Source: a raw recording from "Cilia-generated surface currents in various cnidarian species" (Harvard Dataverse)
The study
The authors filmed live cnidarians of many groups, including corals, anemones, octocorals, hydrozoans and jellyfish, after adding a concentrated suspension of fluorescent beads to trace any water movement along the body surface. There are usually three specimens or colonies per species, with no recorded treatments or controls.

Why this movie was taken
It is one recording in this cross-species survey, specimen #2 of three of the box jellyfish Carybdea marsupialis, probably a small polyp rather than a medusa (inferred). Beads of 1-5 µm were added at an unrecorded time. It is a magnified colour video under red fluorescence lighting. Beads are bright dots, clumps or clouds, and discs when out of focus. Tissue and background tints depend on the lighting; no tissue stain is recorded and cilia are not labelled. The animal's orientation is unknown, and other objects may be substrate, dish or tools. The round black border is the edge of the optics. The excerpt has 300 frames, 0.0667 s apart, covering 0-20 s of a 53 s video; one frame in two was kept and the image shrunk 1.5x. Scale is about 1 µm/pixel (inferred). Beads can also move by sinking, leftover flow or the animal's own movements, or stick in mucus; whole-view shifts and focus or brightness changes can come from the camera or operator.

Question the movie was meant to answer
Do beads near the animal's surface move relative to it, and if so, where, in which direction and how fast?

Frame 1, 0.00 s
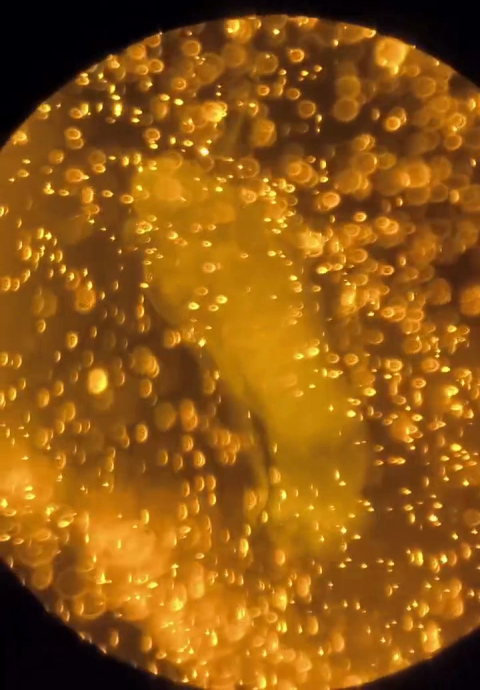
The animal is probably a cubopolyp, the small bottom-living stage of the box jellyfish *Carybdea marsupialis*. Its elongated, softly outlined body crosses the field and is roughly half a millimetre long at the inferred scale. Cnidarian polyps are built from two epithelia, an outer epidermis and an inner gastrodermis, separated by mesoglea and surrounding a gut that opens at a single mouth. Contractile epithelial cells bend or shorten the body, and in many cnidarians beating cilia on epidermal cells drive water along the surface, moving particles, mucus and dissolved gases. Whether this polyp's epidermis does so is what the beads test: steady transport that follows the body contour would suggest ciliary pumping, whereas drift shared by all beads would point to sinking or leftover flow.

At this moment the body is extended rather than balled up. A narrow, curved strip of tissue lies along one flank, perhaps a fold or a tentacle, but no mouth or tentacle crown can be identified with confidence, so oral and aboral ends remain open. Beads surround the polyp at many depths, and those overlying it may be stuck to it or suspended above. A dense bead cloud beside one end may be settled or mucus-bound clumps. One frame cannot reveal flow, and the beads' elongated shapes may be optical.

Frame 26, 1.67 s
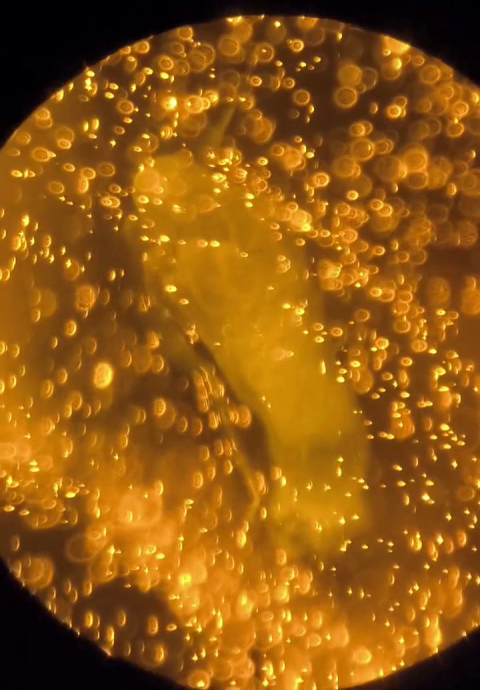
The polyp stays extended and nearly in place while water streams along its body toward the end bearing a thin projection, fastest beside the tissue. Along both flanks of the half nearest that end, beads within about 20 µm of the outline travel at roughly 25 µm/s at the inferred scale, and several crossing its margins reach 50-60 µm/s. By 70-110 µm away they cover only 7-9 µm/s in that direction. The paths bend with the body's shoulders and leave the projecting end obliquely at about 30 µm/s. A stream imposed from outside should slow toward a solid surface, so this profile suits epidermal cilia dragging water along, although bead depth is unknown and no cilia are visible.

Over the opposite end many beads barely move, while a loose group and the bead cloud beside it drift obliquely toward the body at about 17-23 µm/s. The polyp's pumping may draw that water in, a leftover drift may carry it, or both.

The strip now stands apart from the body as a slender strand, with streaked beads lined up beside it. It could be a tentacle or a mucus thread, and a slight focus change may have helped reveal it, so the oral end remains uncertain.

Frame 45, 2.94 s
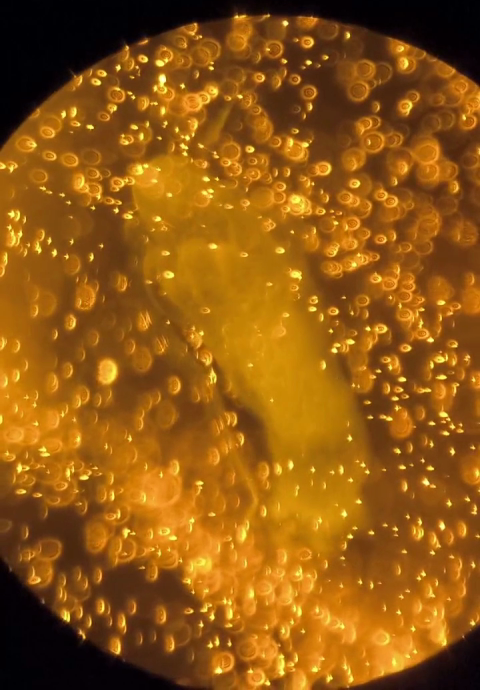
The polyp holds its extended shape while surrounding water keeps moving past it toward the end with the thin projection, so muscular shortening is not driving this flow. The beads lined up beside the narrow strand advance roughly 30-40 µm, near 30 µm/s at the inferred scale, and slide along it rather than staying attached; a passive coating of bead-laden mucus therefore explains them poorly.

The bead cloud beside the opposite end travels obliquely at about 17 µm/s. Beads at the margins nearer the projecting end typically move at 20-26 µm/s, with the fastest above 50 µm/s, and on the flank opposite the strand they slow to about 7 µm/s by 70-110 µm away. The cloud's motion is therefore not a uniform drift that could account for the flank streams. A current made at the epidermis fits better, with the cloud perhaps drawn in or carried by a separate drift. A large bright bead between cloud and body shifts only a few micrometres, so depth also matters. Beyond the projecting end, beads fan outward mainly toward the strand's side, as water leaving a ciliated surface would.

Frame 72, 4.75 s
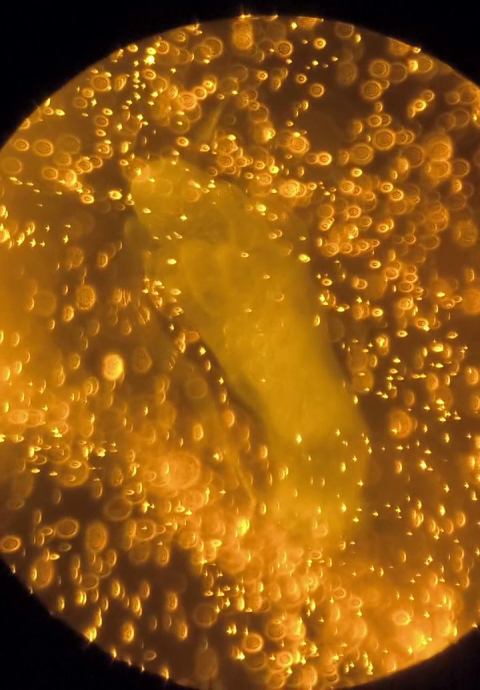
The polyp keeps its extended posture, and water still streams past it without any visible body-wall contraction, so the flow is sustained rather than a brief stir from a muscular twitch. Along the narrow strand and the flank above it, beads run parallel to the body toward the projecting end at about 30-40 µm/s, and some on either margin exceed 50 µm/s. The outlying cloud travels more obliquely, closing on the body at nearer 14-17 µm/s. Opposite the strand, transport falls from about 18 µm/s just outside the tissue to 10 µm/s at 40-70 µm and almost nothing beyond 110 µm. Transport that is fastest at the epidermis and dies away outward is what ciliary pumping would produce; a current merely deflected by the body should slow near its surface.

The opposite end behaves differently: most beads overlying it creep or stay put and only a few advance near 20 µm/s, so many are probably stuck or in slow water there. Several large, defocused beads around the polyp stay put, probably resting on the dish, which rules out a whole-view shift as the cause of the motion. The tissue outline at the projecting end becomes clearer, perhaps through slight bending or a focus change.

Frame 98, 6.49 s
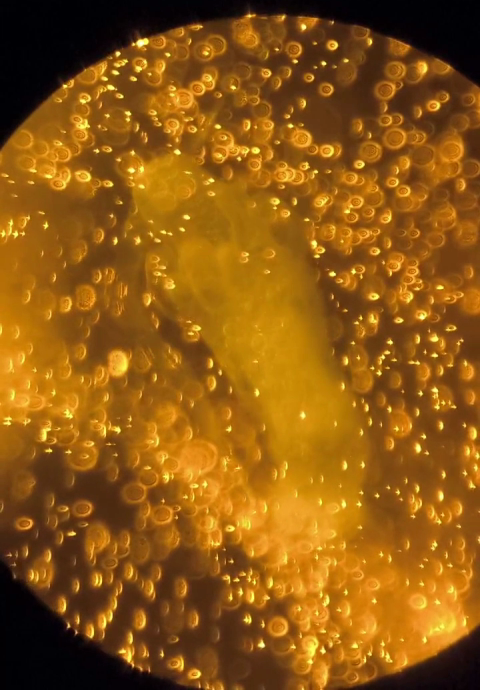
The polyp stays extended while a layer of water beside the half nearest the projecting end keeps sweeping along its surface, with no muscular contraction to drive it. Beads at the flank margins there typically move at 30-36 µm/s, and the fastest, rounding the shoulder and the projecting end, reach 60-70 µm/s. Opposite the strand the stream falls to about 10 µm/s at 40-70 µm from the body and to almost nothing beyond 110 µm. Individual beads speed up as they come alongside the tissue and turn with its contour, which suits aligned ciliary beating better than a background current parting around an inert body.

The outlying cloud converges on the opposite end at 14-17 µm/s and now partly veils it. One bead over that end slides near 18 µm/s, but most there creep or stay fixed. Water leaves obliquely on the strand's side of the projecting end at about 17 µm/s, whereas beads farther from the opposite flank move away at only 5-7 µm/s. The inflow could be entrained by the polyp or include a leftover drift.

The strand fades while internal folds sharpen, probably through a small change of focus or depth, so its identity stays unresolved.

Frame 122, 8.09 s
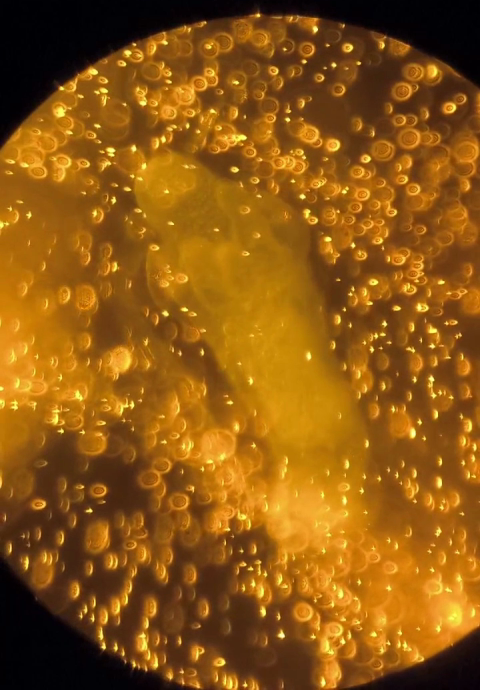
The stream at the polyp's surface persists and remains clearly faster than the surrounding drift, as a current driven at its epidermis would be. A bright bead overlying the body travels about 75 µm toward the projecting end, near 48 µm/s at the inferred scale and without a jerk that would suggest muscle contraction. Other beads following the strand-side flank and the projecting end run at 45-65 µm/s. On the opposite flank, transport drops from about 24 µm/s beside the tissue to 9 µm/s at 40-70 µm and near zero beyond 110 µm. The bead's height is unknown, so a faster water layer above the polyp cannot be excluded, but such a layer would not by itself make beads hug both margins.

Beads in the cloud beside the opposite end move obliquely toward the body at only about 15 µm/s. Beyond the opposite flank, near the projecting end, beads still move outward at roughly 5-11 µm/s, maintaining the diverging outflow. The body remains extended, and the rounded margin of the projecting end and a lobe on the strand's side look sharper, probably through focus or a slight turn. Mouth and tentacles remain unidentified.

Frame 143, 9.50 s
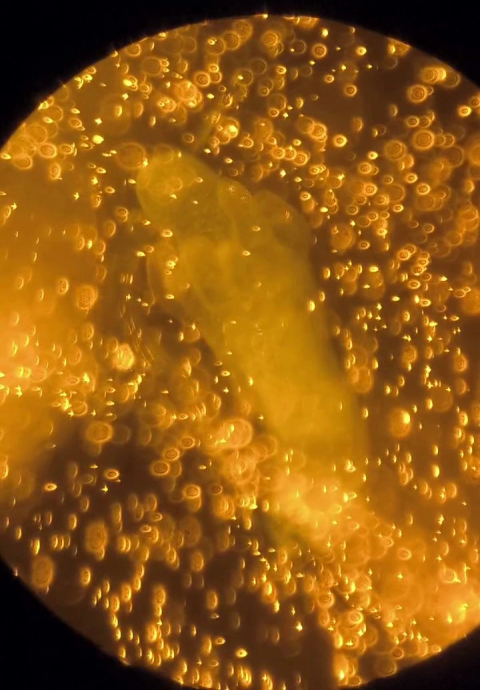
The current sweeping along the polyp continues, while the tissue at the projecting end changes shape slightly. On the flank opposite the strand, the shoulder there goes from an almost continuous edge to a rounded lobe set off by a shallow notch, and an inner fold becomes clearer. This develops gradually while the rest of the body keeps its length, so local tension in contractile epithelial cells or a slight roll is more likely than general shortening; refocusing may add to it.

A bright bead over mid-body again runs toward the projecting end at roughly 35-45 µm/s, roughly twice the 15-20 µm/s of beads approaching the opposite end. Repetition of this faster path supports ciliary driving, although the bead's height is still unknown. Outflow beyond the lobed flank remains about 10-13 µm/s.

As the bead cloud advances along the opposite end, its trailing edge uncovers tissue there. That part of the polyp was probably hidden, so its exposure need not mean elongation, and at least this part of the cloud is not anchored in mucus.

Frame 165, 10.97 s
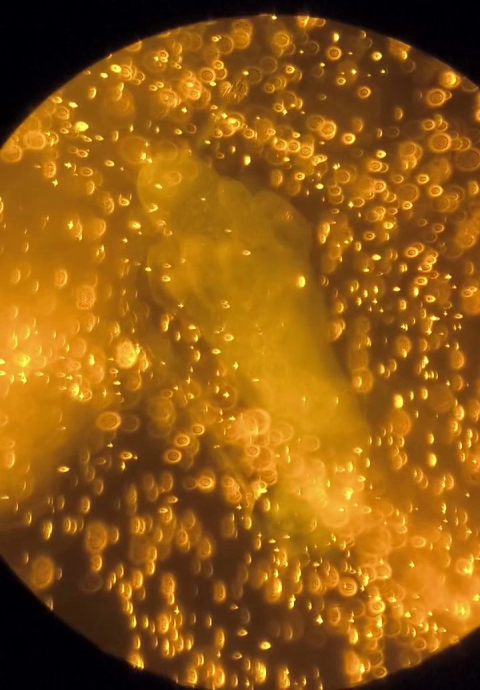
The polyp remains extended and its surface stream continues, while a single bead appears to be caught on the tissue. A bright bead near the lobed flank first advances about 30-40 µm toward the projecting end, then nearly stalls over the epidermis for roughly the last second. Neighbours a few tens of micrometres away keep moving at about 27 µm/s along the same flank, so the current has not stopped. Contact with sticky mucus would explain this, or the bead may have left the faster layer.

On the strand's side, beads just outside the margin typically move at 35 µm/s and some exceed 50 µm/s, against 14 µm/s at 40-70 µm and 8 µm/s beyond 70 µm. Beads beside the opposite end still travel obliquely toward the body at about 14-16 µm/s, and those beyond the projecting end move outward on the strand's side at about 16 µm/s. Those outer speeds are alike, but the faster band between them hugs the epidermis, which a shared background current would not explain.

As the cloud clears, more of the opposite end's margin is exposed. A small bead clump there slides along the flank at about 14 µm/s, so it is not firmly anchored.

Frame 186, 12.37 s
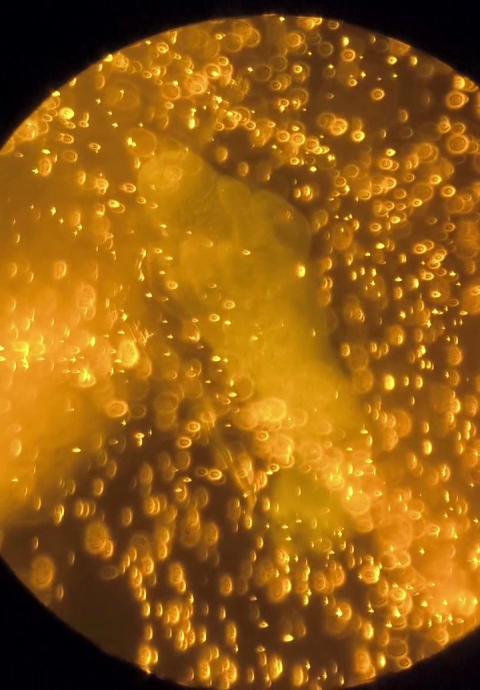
The stream along the extended polyp continues beside beads that hardly move, so mobile water and adhering particles now lie close together on the same tissue. The bright bead near the lobed flank remains nearly still at first, shifts about 14 µm toward the projecting end around 11.7-11.9 s, then stalls again. Another over mid-body stays within a few micrometres throughout. Mucus adhesion is likely, though beads resting in slow water could look similar.

Free beads beside that flank pass at about 28 µm/s, those beside the strand-side margin at about 34 µm/s, and beads rounding the projecting end at nearly 40 µm/s. At 70-110 µm from the body they make only 5-12 µm/s toward that end, so the fastest transport still belongs to the surface, as expected from beating epidermal cilia. Beside the opposite end, beads approach obliquely at about 14-16 µm/s. The bead clump slides farther along the body and the cloud uncovers more tissue, confirming passive transport there.

Fine streaks reappear along the strand's course as beads pass, while its end stays in place. An anchored tentacle or mucus thread would fit, its transparent body perhaps bending the beads' light.

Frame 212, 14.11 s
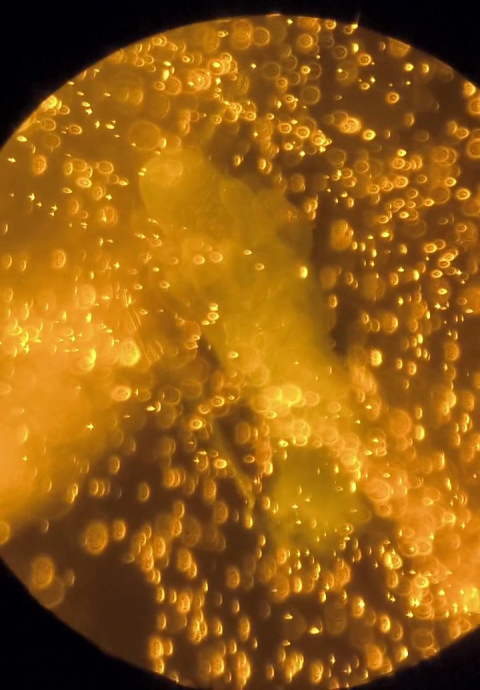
The polyp stays extended and continues to move water along its surface. Beads just outside either flank near the projecting end typically travel at 28-29 µm/s, and one passing close over that end reaches 57 µm/s, whereas on the lobed side transport drops to 11 µm/s at 40-70 µm and about 4 µm/s beyond. Two beads over the mid-body remain nearly still in the midst of this stream, probably held by mucus. Adhesion explains those beads but not the fast band, for which ciliary driving remains the better reading.

The bead veil clears from the opposite end at roughly 15 µm/s, exposing a broad, rounded margin, while beads beside the strand move at a similar 15-18 µm/s.

The lobed flank keeps its two rounded lobes and the notch between them; its uneven, scalloped look after about 13.5 s comes largely from beads passing along the edge. The projecting end creeps only a few micrometres toward that flank, without overall shortening.

The strand now resolves as a continuous, tapering band with a tint like the body's. This makes a slender tissue process, perhaps a tentacle, likelier than the mucus thread I had left open. A bead at its tip stays fixed while neighbours pass, so it is probably stuck there.

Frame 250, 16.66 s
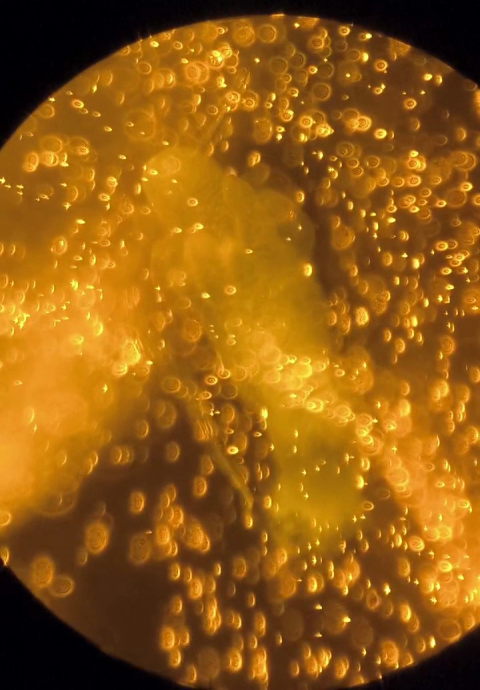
The polyp's surface stream persists while its tentacle-like strand reads more clearly as living tissue. On the lobed flank, free beads just outside the margin move at about 27 µm/s, falling to 11 µm/s at 40-70 µm and 5 µm/s by 70-110 µm, and the fastest beads crossing the shoulder and projecting end approach 60 µm/s. The strand side is less sharply layered, at about 19 µm/s near the margin. The bright bead on the lobed flank shifts only about 5 µm while these pass it, so it is still held at the surface. Clumps outside the strand drift obliquely toward the polyp at about 14 µm/s, too slowly to account for the fast band.

The strand's band appears broader and can be followed farther back beside the body toward mid-flank, while its tip and the bead stuck there stay in place. Nearby beads are drawn into fine parallel streaks where they cross its base, as a transparent cylinder refracting their light would do. A focus or bead-cover change could account for the extra visible length, so extension is not established.

The lobed flank keeps its two lobes and notch; passing beads make its edge look smooth or notched in turn, so no epidermal contraction needs to be invoked.

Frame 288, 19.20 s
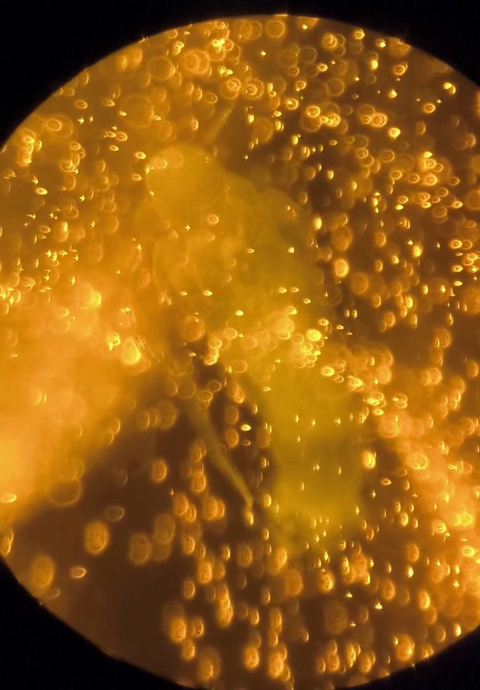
The polyp's surface lets go of a bead it had held, and the stream carries it off along the tissue. The bright bead on the lobed flank, almost still until about 16.7 s, now travels roughly 50 µm beside the margin toward the projecting end, near 20 µm/s. Release from mucus would explain this, and its path shows that water at that flank was moving all along. Beads rounding the shoulder and projecting end reach about 50 µm/s, while those 70-110 µm from the lobed flank make about 6 µm/s, so fast transport still hugs the epidermis. A bead between strand and flank, nearer the opposite end, travels at only about 13-14 µm/s, and the veil clears more of that end.

Two slender processes now read as parts of the body. The strand beside the flank is smooth, continuous and broadest toward mid-flank, and it holds its place as beads pass. At the far end, the thin projection sharpens into a tapering band with tissue-like tint from about 18.3 s. Focus or bead clearing probably reveals both, so growth is not shown. If both are tentacles, the mouth probably lies toward the projecting end, since cubopolyps bear tentacles in a ring around the mouth region. Polyps described as *Carybdea* have solid tentacles with a stinging capsule in the tip (PMC3893091), so the fixed bright spot at the strand's tip could be such a knob rather than a stuck bead.

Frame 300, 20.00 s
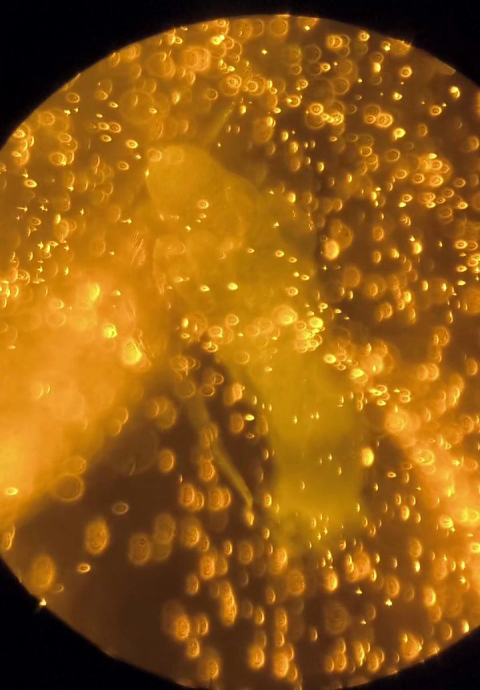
The polyp stays extended and both slender processes hold position, while water at its surface carries several beads quickly along the body past others that stay put. The bright bead recently freed from the lobed flank follows the margin, turns around the shoulder and covers about 35 µm, near 44 µm/s at the inferred scale and faster than before. A bead over mid-body runs about 35 µm toward the projecting end at a similar speed, while beads close beside it shift only a few micrometres. Another over the tissue nearer that end covers about 20-25 µm, and a large bead just outside the lobed flank travels a similar distance along the body. Between strand and flank, a bead moves obliquely at only about 17 µm/s, and beads over the opposite end hardly advance.

Fast paths that bend with the tissue and speed up near the projecting end suit epidermal cilia driving water that way, with slow neighbours probably adhering to mucus or the body surface. Muscle contraction is not the driver, as the body shows no shortening. Bead height remains unknown and the cilia themselves are not seen, so ciliary pumping is the favoured explanation rather than a demonstrated one.

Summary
A cnidarian polyp can move water past itself by shortening contractile epithelial cells or, in many species, by beating epidermal cilia. This probable *Carybdea* polyp stayed extended from 0 to 20 s without shortening, so muscle contraction did not drive the flow. Throughout, water streamed along both flanks toward the end bearing a thin projection. Beside the half nearest that end, beads within about 20 µm of the tissue typically moved toward it at 20-35 µm/s, and the fastest, rounding the shoulder and projecting end, at 50-70 µm/s. On the lobed flank this fell to about 10 µm/s at 40-70 µm and almost nothing beyond 110 µm. The opposite end was quiet: beads over it mostly crept or stayed fixed, while a cloud beside it approached obliquely at about 14-17 µm/s, crossed it and uncovered it. A bead caught on the lobed flank at about 10 s was released near 16.7 s and carried around the shoulder. The projecting end crept roughly 15-20 µm between about 5 and 19 s, outward and toward the lobed flank, while mid-body held still; slow bending, rolling or slight extension could do this. Two slender processes, probably tentacles, became clearer by 19-20 s, leaving the oral end likely but unproven.

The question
Yes, beads near the polyp move relative to it. Beads stuck over mid-body stayed within about 4 µm for many seconds while others streamed past. The direction is along the body toward the projecting end, then off obliquely, mainly on the strand's side. Speed at the inferred scale is typically 20-35 µm/s at the surface of the half nearest that end, 50-70 µm/s at most, and 3-15 µm/s over the opposite end. Flow that is fastest beside the tissue, follows its contour and persists for 20 s favours an epidermal, probably ciliary, drive, because a background stream should slow toward a solid surface. In recordings of two other specimens the fastest beads, roughly 20-30 µm/s, also lie beside or over the animal. Cilia are not visible, bead height is unknown and there is no arrested control, so the cause is favoured rather than proven. The oblique drift beside the opposite end, about 15 µm/s, may be entrained or leftover flow.

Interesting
1. The two ends behave differently in the same water. Near the projecting end, beads are fastest beside the tissue; at the opposite end on the strand's side they make about 3-5 µm/s within 30 µm of it but about 15 µm/s farther out, as beside an inert wall. Pumping may be confined to, or stronger on, the half nearest the projecting end. Confidence is moderate for the contrast, low for the cause, because depths differ. Ciliary staining along the body and tracking after ciliary arrest would test it.

2. One bead held on the lobed flank for over six seconds, apart from a shift of about 14 µm, then left along the margin, first near 20 and later 44 µm/s. Sticky mucus could catch particles and release them into the ciliary stream, a possible route for cleaning or feeding. Confidence is high for the hold and release, low for mucus. Lectin staining of mucus with confocal bead tracking would show whether held beads touch it.

3. The strand beside the flank keeps a bright spot at its tip and is a tapering, tissue-like band by 14-20 s. It may be a tentacle bent back along the body, tipped by a stinging-cell knob, as known in *Carybdea* polyps (PMC3893091), or by a stuck bead. Confidence is moderate for tentacle, low for the knob. Focus stacks and a nematocyst stain would resolve its attachment and tip, and locate the mouth.

